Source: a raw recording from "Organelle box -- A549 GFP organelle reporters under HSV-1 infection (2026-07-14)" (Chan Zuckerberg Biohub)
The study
Live A549 human lung adenocarcinoma cells, each well carrying one GFP-tagged organelle marker (six markers in all), are left uninfected or given mCherry-tagged herpes simplex virus 1 (HSV-1) at MOI 3 and imaged on a spinning-disk confocal. For this marker there are 32 infected fields (wells C4, D4) and 18 uninfected fields (A4, B4).

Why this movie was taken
It is one infected field of many, recorded systematically and not chosen for what it shows. Top left: GFP-tagged MAP1LC3B, a marker for autophagosomes (maximum projection, which may not span the cells' whole depth). Top right: label-free phase, one plane. Bottom left: the virus's mCherry, which fills infected cells, one plane. Bottom right: Hoechst (DNA), one plane. Seven frames, at 0, 3, 6, 9, 12, 15 and 18 h after virus was added; 0.351 µm per pixel. Cells can move, divide or detach unseen between frames. Fluorescence is reduced in size and shown at fixed contrast with gamma 0.7; the brightest parts can saturate. Bleaching, drift and focus are not corrected.

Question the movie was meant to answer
Do the MAP1LC3B signal, the cells' shape and their nuclei change over 18 h after HSV-1 is added, and if so how and when relative to any viral mCherry signal?

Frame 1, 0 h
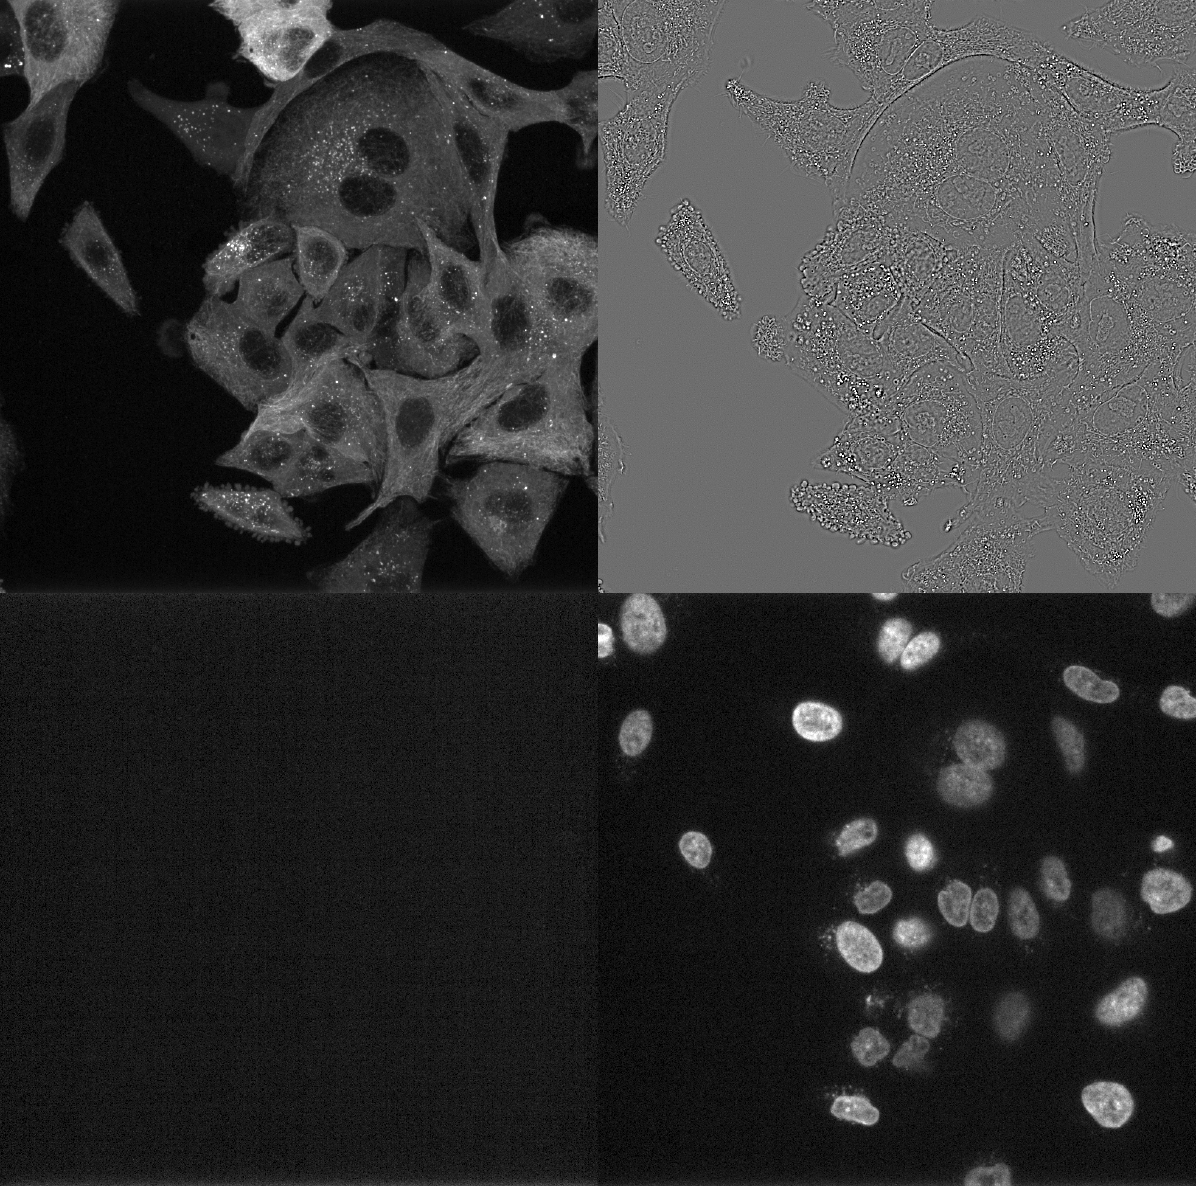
These A549 lung carcinoma cells carry GFP-LC3B, which exists in two pools. Most sits soluble in the cytosol, and when autophagy runs, some is conjugated to phosphatidylethanolamine on forming autophagosomes and appears as puncta until lysosomes degrade or quench it. Puncta therefore count a standing stock, so more of them could mean faster formation or slower clearance. Here the cells show a basal state: diffuse LC3B fills the cytoplasm, is weaker in most nuclei, and is joined by scattered puncta, many beside the paired nuclei of a giant, flat, apparently binucleate cell. Fibrous texture in several cells probably reflects LC3 associating with microtubules.

HSV-1 must enter, deliver its genome to the nucleus and express genes before its mCherry can accumulate, so the absence of signal now fits virus just added and says nothing about which cells will be infected. In other work, HSV-1 ICP34.5 binds Beclin 1 and restrains autophagosome formation in neurons and fibroblasts, but not in every cell type: in corneal epithelial cells it had no effect (PMC9655901). Infection also reorganises chromatin and rounds cells.

Most cells are spread and adherent, with smooth oval nuclei. The population is not uniform, however: a spindle-shaped cell at the island's edge is studded with blebs and rich in puncta, and a few nuclei are lobed or fragmented. Uninfected wells show blebbed cells and lobed nuclei at the same hour, so these traits belong to the culture or its handling, not to the virus.

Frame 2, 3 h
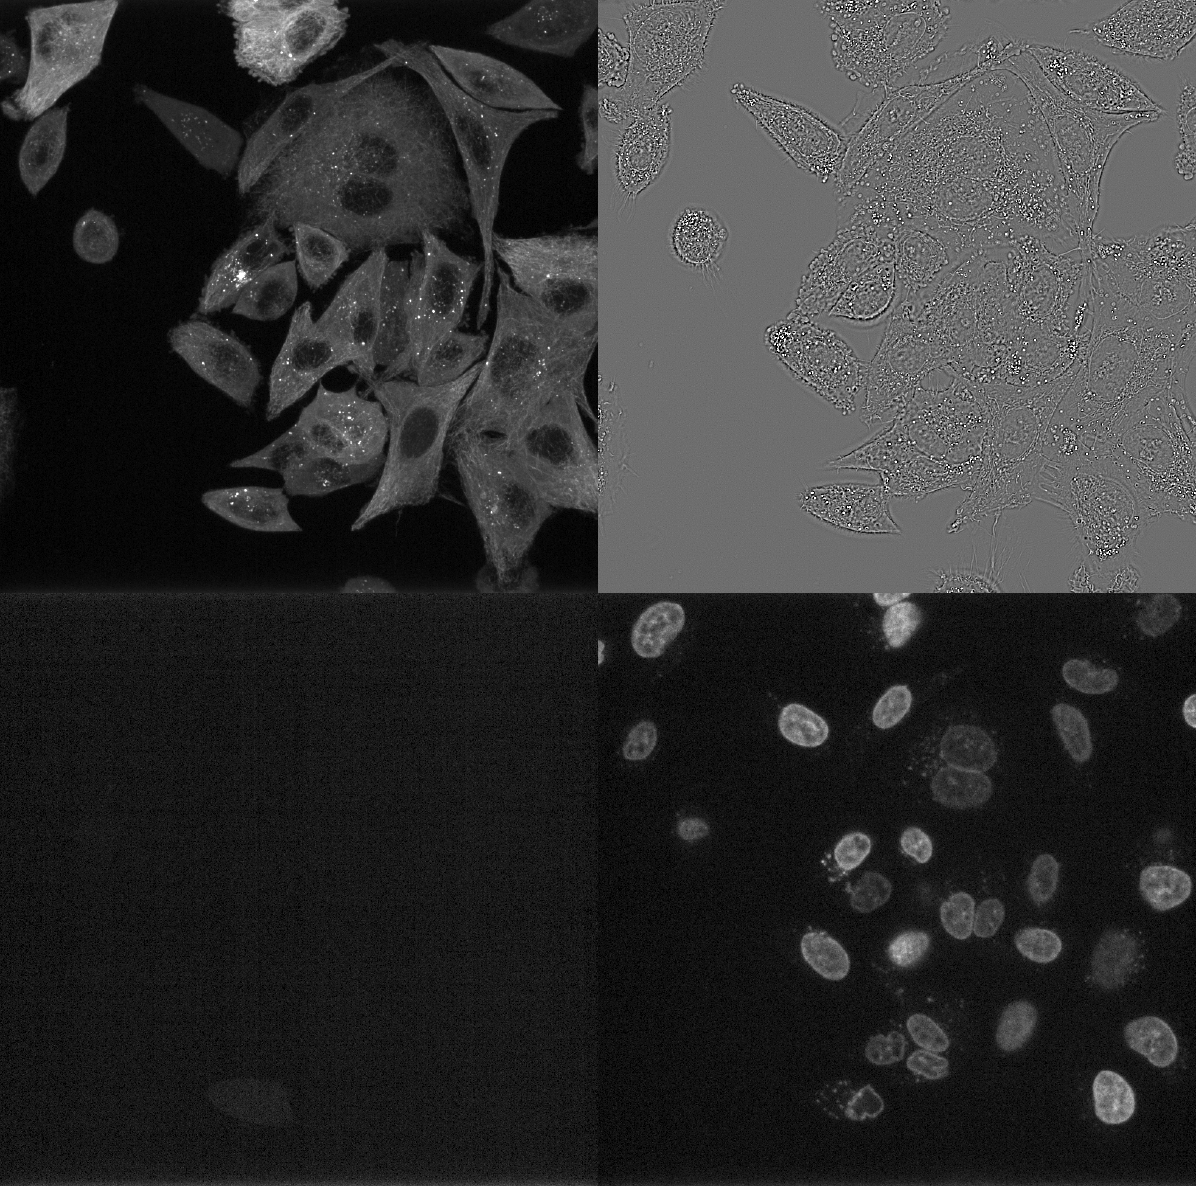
One cell has now clearly begun making detectable viral protein: the spindle-shaped cell at the island's lower edge carries the first faint mCherry. Its Hoechst signal outlines the nuclear rim around a dark interior, where before the nucleus was more evenly filled. This fits chromatin displaced by growing viral replication compartments, as known for HSV-1, though a focus shift could contribute. The cell has also lost its blebs and become smooth. Some LC3 puncta remain, a few in bright clumps, so infection has not cleared its autophagosomes.

Elsewhere LC3 remains mostly diffuse with scattered puncta. In the giant cell the puncta thin out, from roughly 120 to 40, without mCherry; uninfected wells can also lose puncta over these hours, so this need not be viral. A dense cluster beside one nucleus below the giant cell was already there at 0 h and cannot be tied to virus. Neighbours have pulled apart. One isolated cell has rounded and carries a trace of mCherry barely above background, so its rounding may already be viral; for the others, early infection, ordinary motility or handling stress could explain the retraction. At MOI 3 most cells probably received virus, so so few positives likely reflect uneven timing; single-cell imaging elsewhere found HSV-1 gene expression starting more than 3 h apart between cells (PMC5671993).

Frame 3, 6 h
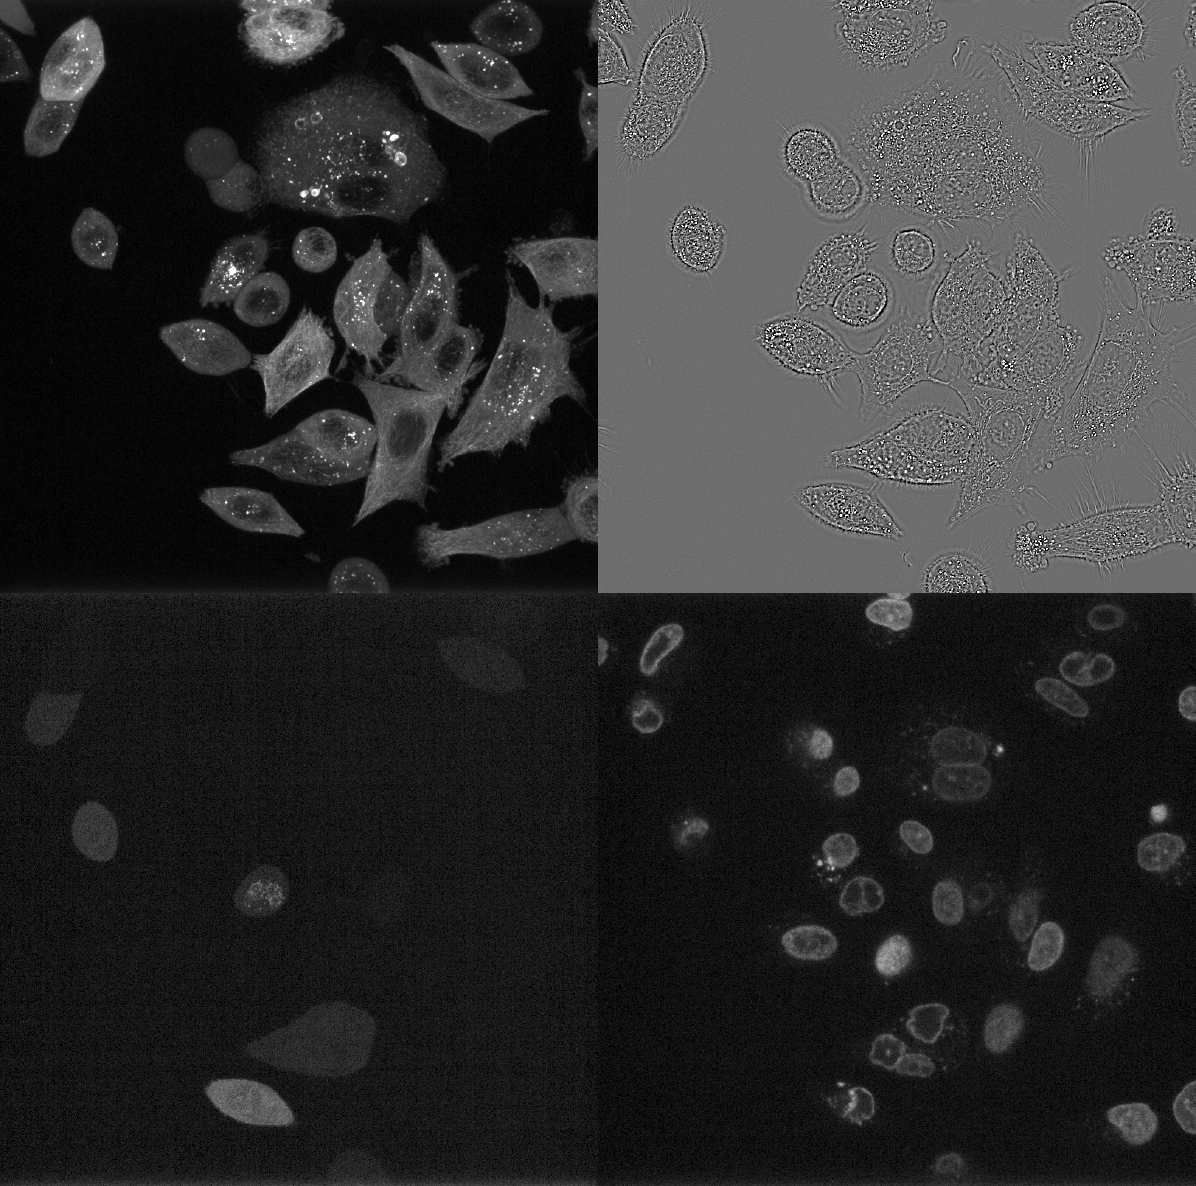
Viral gene expression is now spreading through the population: mCherry has risen in the first spindle cell and appeared in roughly six others, at different levels, which supports uneven timing. In one rounded cell mCherry is granular over a nucleus whose Hoechst signal is split into a rim and a dividing strip, probably viral protein gathering in replication compartments that displace chromatin. Similar rims in most positive cells make a focus shift less likely. A few rimmed nuclei near the top have little or no mCherry, so nuclear remodelling can precede detectable reporter.

The island has broken apart as cells retract, leaving fine fibres; several, including two beside the giant cell, have rounded without clear mCherry. Uninfected fields instead keep spreading over the same hours, so pre-reporter infection is a likelier cause than handling stress. The giant cell itself has drawn in from about 3,100 to 2,200 µm².

LC3 puncta are larger or more numerous in several mCherry-negative cells. The giant cell shows this most, with micrometre-sized LC3 rings, one coinciding with a Hoechst-bright body: perhaps LC3-coated engulfed debris, or an enlarged autolysosome. Puncta do not simply track mCherry.

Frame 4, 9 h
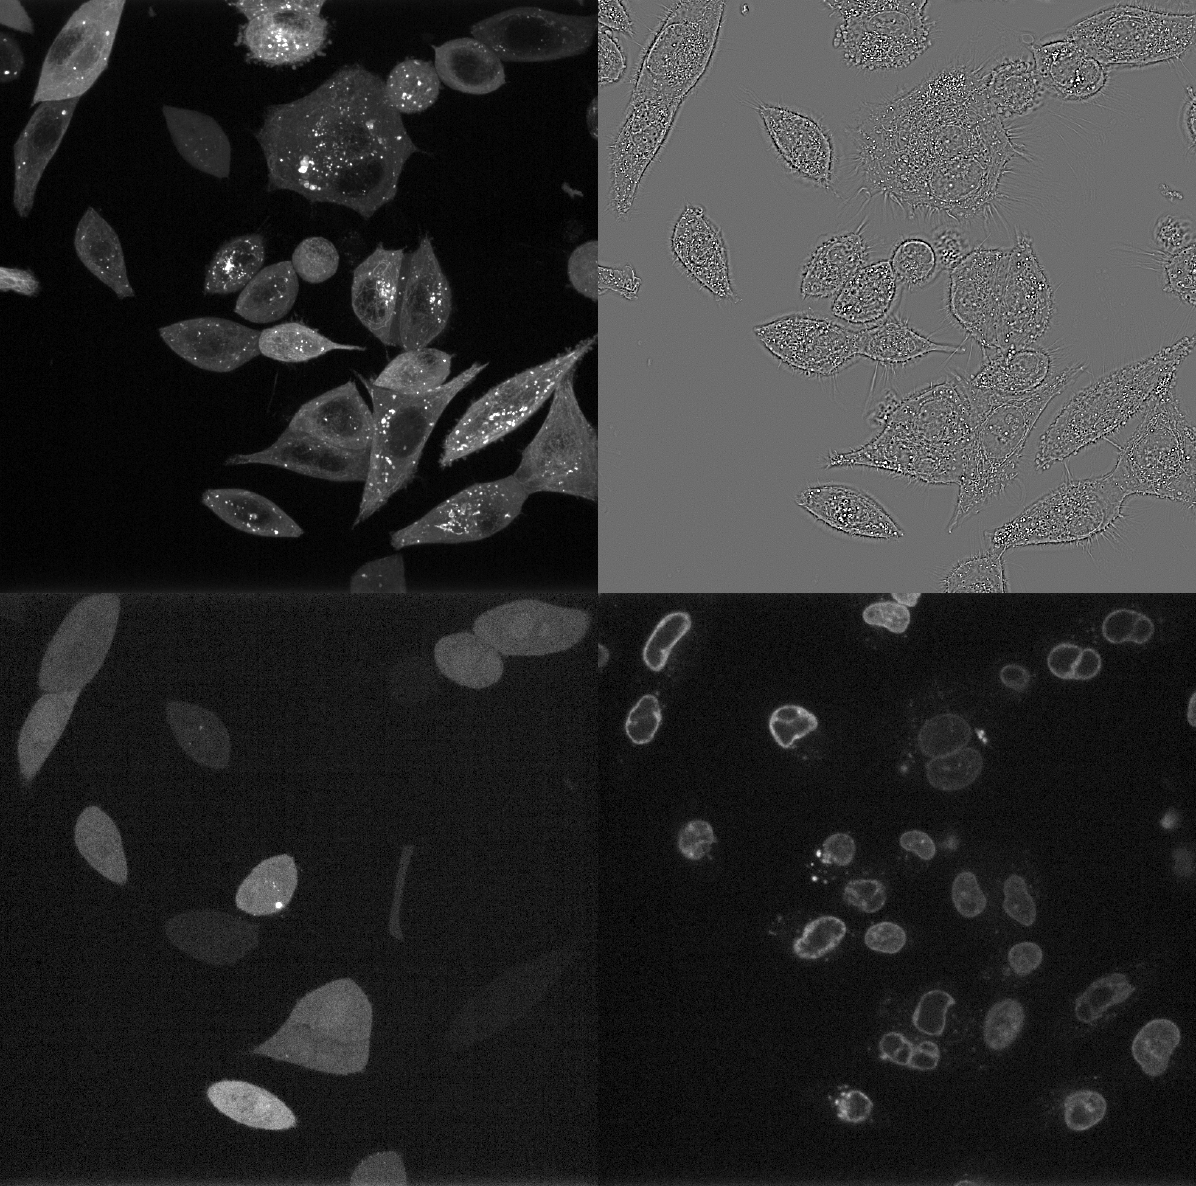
Infection has now passed into broad viral expression. About a dozen cells carry mCherry, roughly twice as many as before, and earlier positives are brighter. The upper cell of the pair at the left edge had a rimmed, hollow nucleus with at most a trace of mCherry at 6 h and is now positive, supporting nuclear remodelling ahead of detectable reporter. In the previously granular cell, mCherry now fills the whole cell, leaving a few faint nuclear granules and one bright spot near its edge, perhaps an aggregate.

That cell has also elongated from a rounded shape, so rounding here can be reversible. Most positive cells are smooth, compact and lens- or spindle-shaped.

LC3 diverges: the touching positive pair loses bright puncta and those of a newly positive cell to its left shrink, consistent with ICP34.5 restraint or with faster clearance, although the first spindle cell keeps its own. Puncta accumulate in cells with little or no mCherry, including the triangular cell beside that pair and a narrowing, barely positive cell. These could be in early infection or stressed. The giant cell remains negative and has shrunk to about half its starting area. A neighbouring spindle cell has rounded up against its edge, full of LC3 puncta, with a small rimmed nucleus and a trace of mCherry.

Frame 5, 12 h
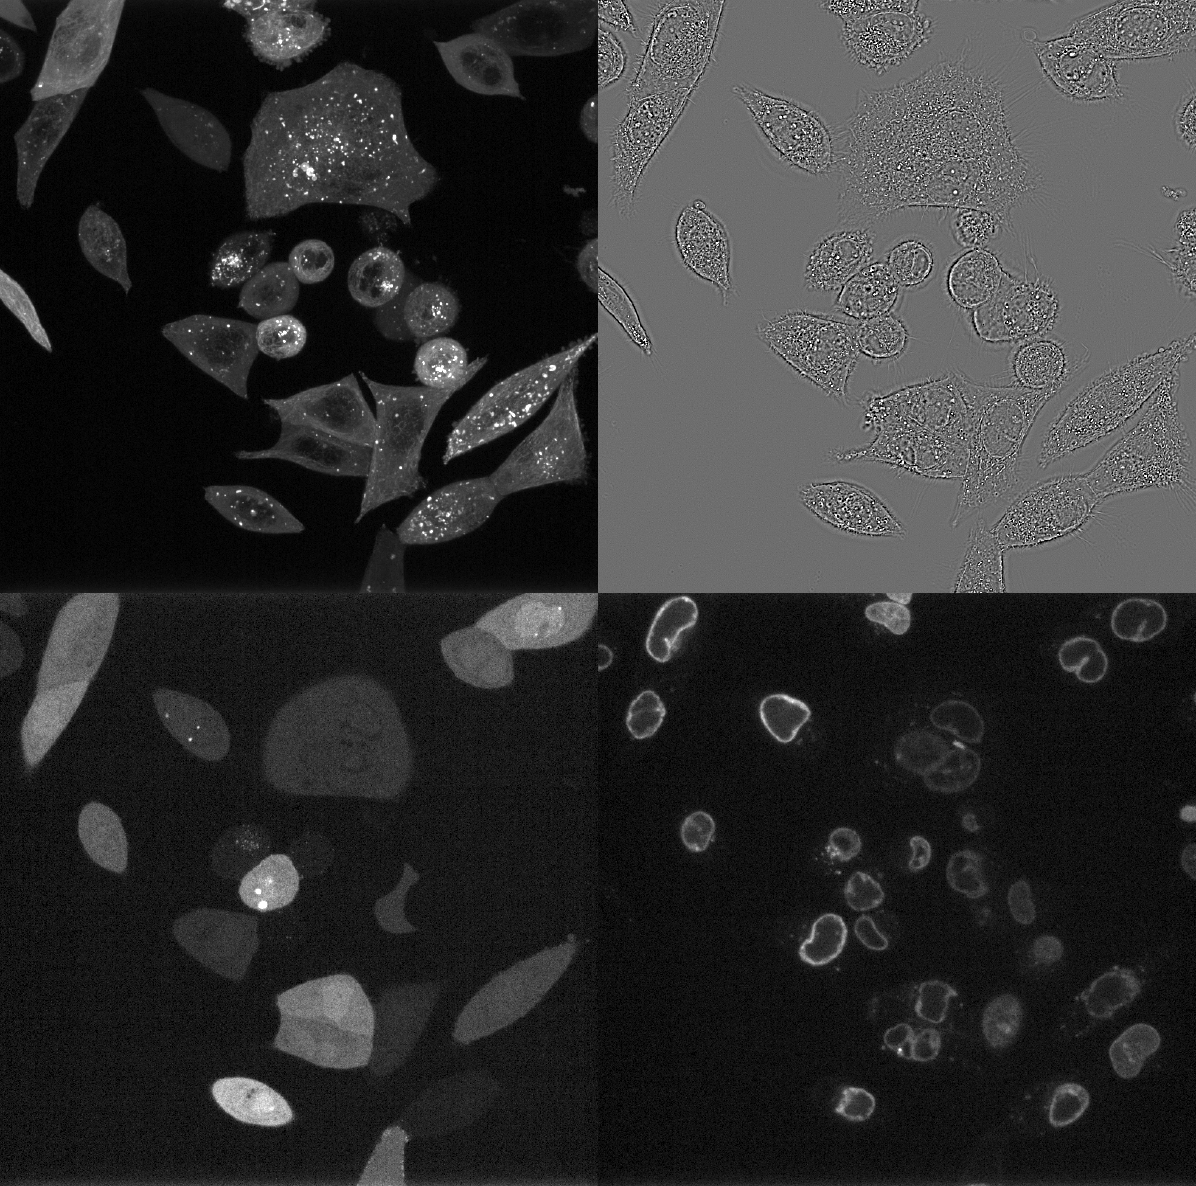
The giant cell has probably fused with its neighbour. The puncta-rich round cell that touched it at 9 h is gone, and the giant cell now holds three nuclei where only two lay before, spreads LC3 puncta throughout a larger cytoplasm and turns faintly mCherry-positive. The extra nucleus lies on the side where the round cell sat and, like that cell's nucleus, is already rimmed, while the original two are still partly filled. The merger itself fell between frames, so detachment of the round cell plus a hidden third nucleus remains possible; fusion is rare with wild-type HSV-1 (PMC5962101).

Elsewhere several early-positive nuclei have lost internal Hoechst strands, leaving smooth rims, as expected if replication compartments merge and press chromatin outward. In one top-edge cell, mCherry is enriched over such a nucleus. A puncta-rich central cell repeats the granular nuclear mCherry seen at 6 h.

The triangular cell loses most LC3 puncta as faint mCherry appears, while its nucleus is still filled, so reporter can also precede chromatin displacement. The narrowing cell has brighter mCherry yet keeps many large puncta.

Several neighbours have rounded with little or no mCherry, and two of their nuclei are already hollowing. Compact rounding can brighten LC3 in projection without new synthesis. Two rounded cells border a crescent-shaped positive cell wedged between them.

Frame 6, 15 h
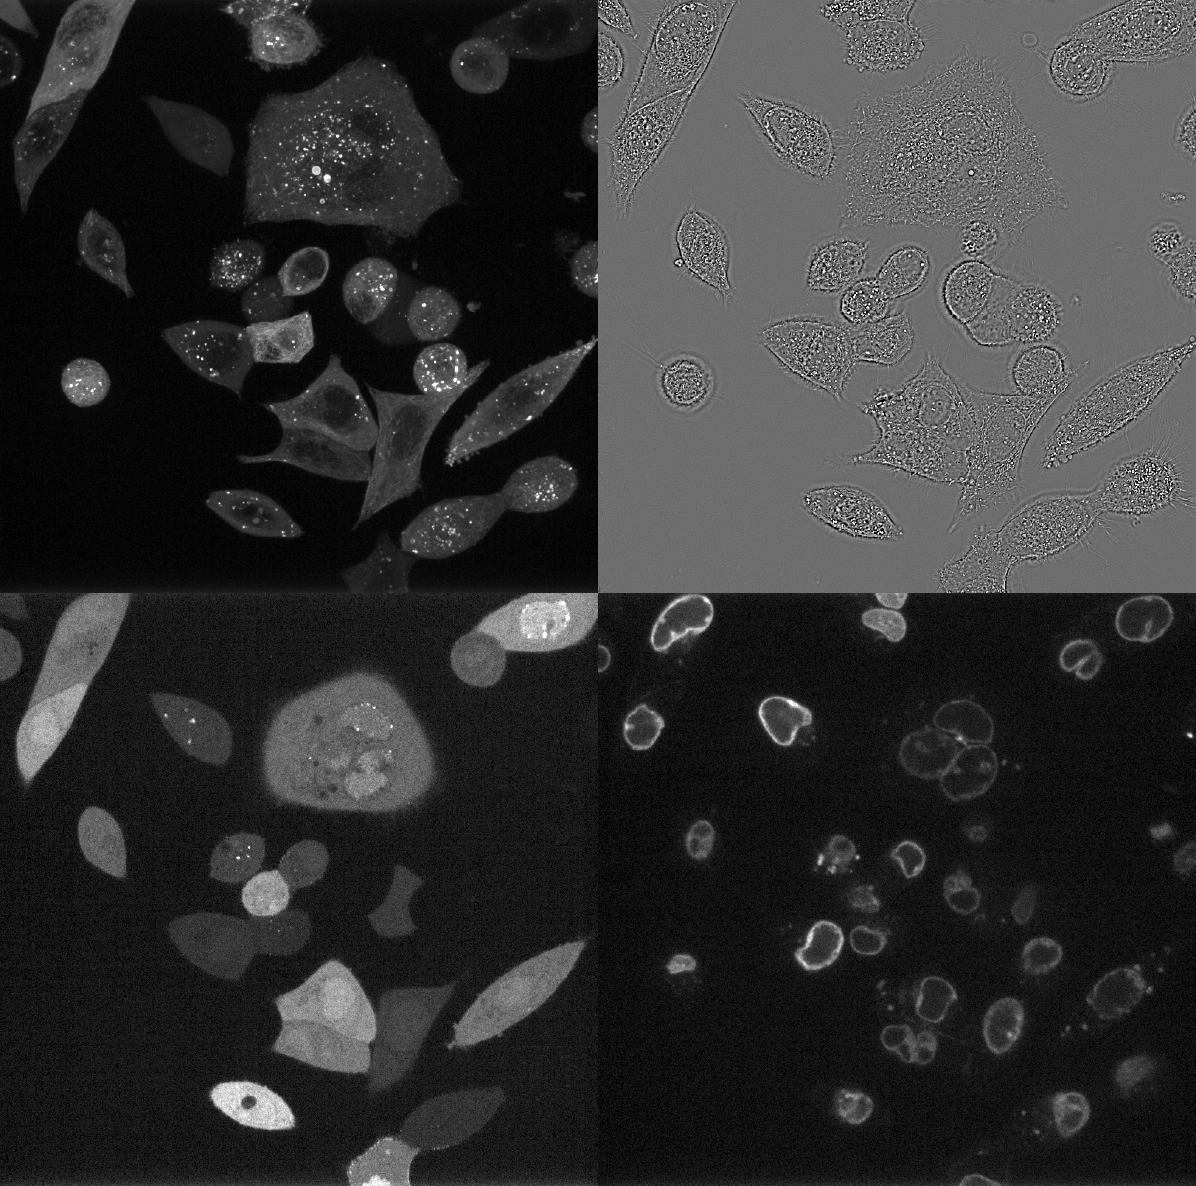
Late viral expression now reaches the giant cell: its mCherry rises sharply and concentrates in patches over all three nuclei, while Hoechst in the two original nuclei thins toward outlines. The nucleus that appeared at 12 h was hollow first and is the one with the clearest bright dots along its rim. All three in one evenly positive cytoplasm fits fusion with a cell further into infection, and makes simple overlap less likely. The cell has also re-spread almost to its starting area. The top-edge cell's nuclear mCherry strengthens into peripheral clumps, fitting viral protein gathering in replication compartments or assembling there. The puncta-rich central cell has moved from granular nuclear mCherry to whole-cell signal with a few bright spots, repeating the earlier sequence.

LC3 puncta fall in the narrowing cell as mCherry climbs and nearly vanish from the triangular cell, whose nucleus now hollows, so restraint or clearance came later there. The giant cell keeps its stock, merely spread over more cytoplasm. The cell at left that turned positive at 9 h gains puncta, so loss is not permanent.

A rounded cell beside that one has re-spread, with fibrous LC3 and faint mCherry. Another at lower right rounds without clear mCherry. Above the triangular cell, a round cell's nucleus hollows with none. A round, puncta-rich mCherry-negative cell with a compact nucleus appears at left, probably having drifted in.

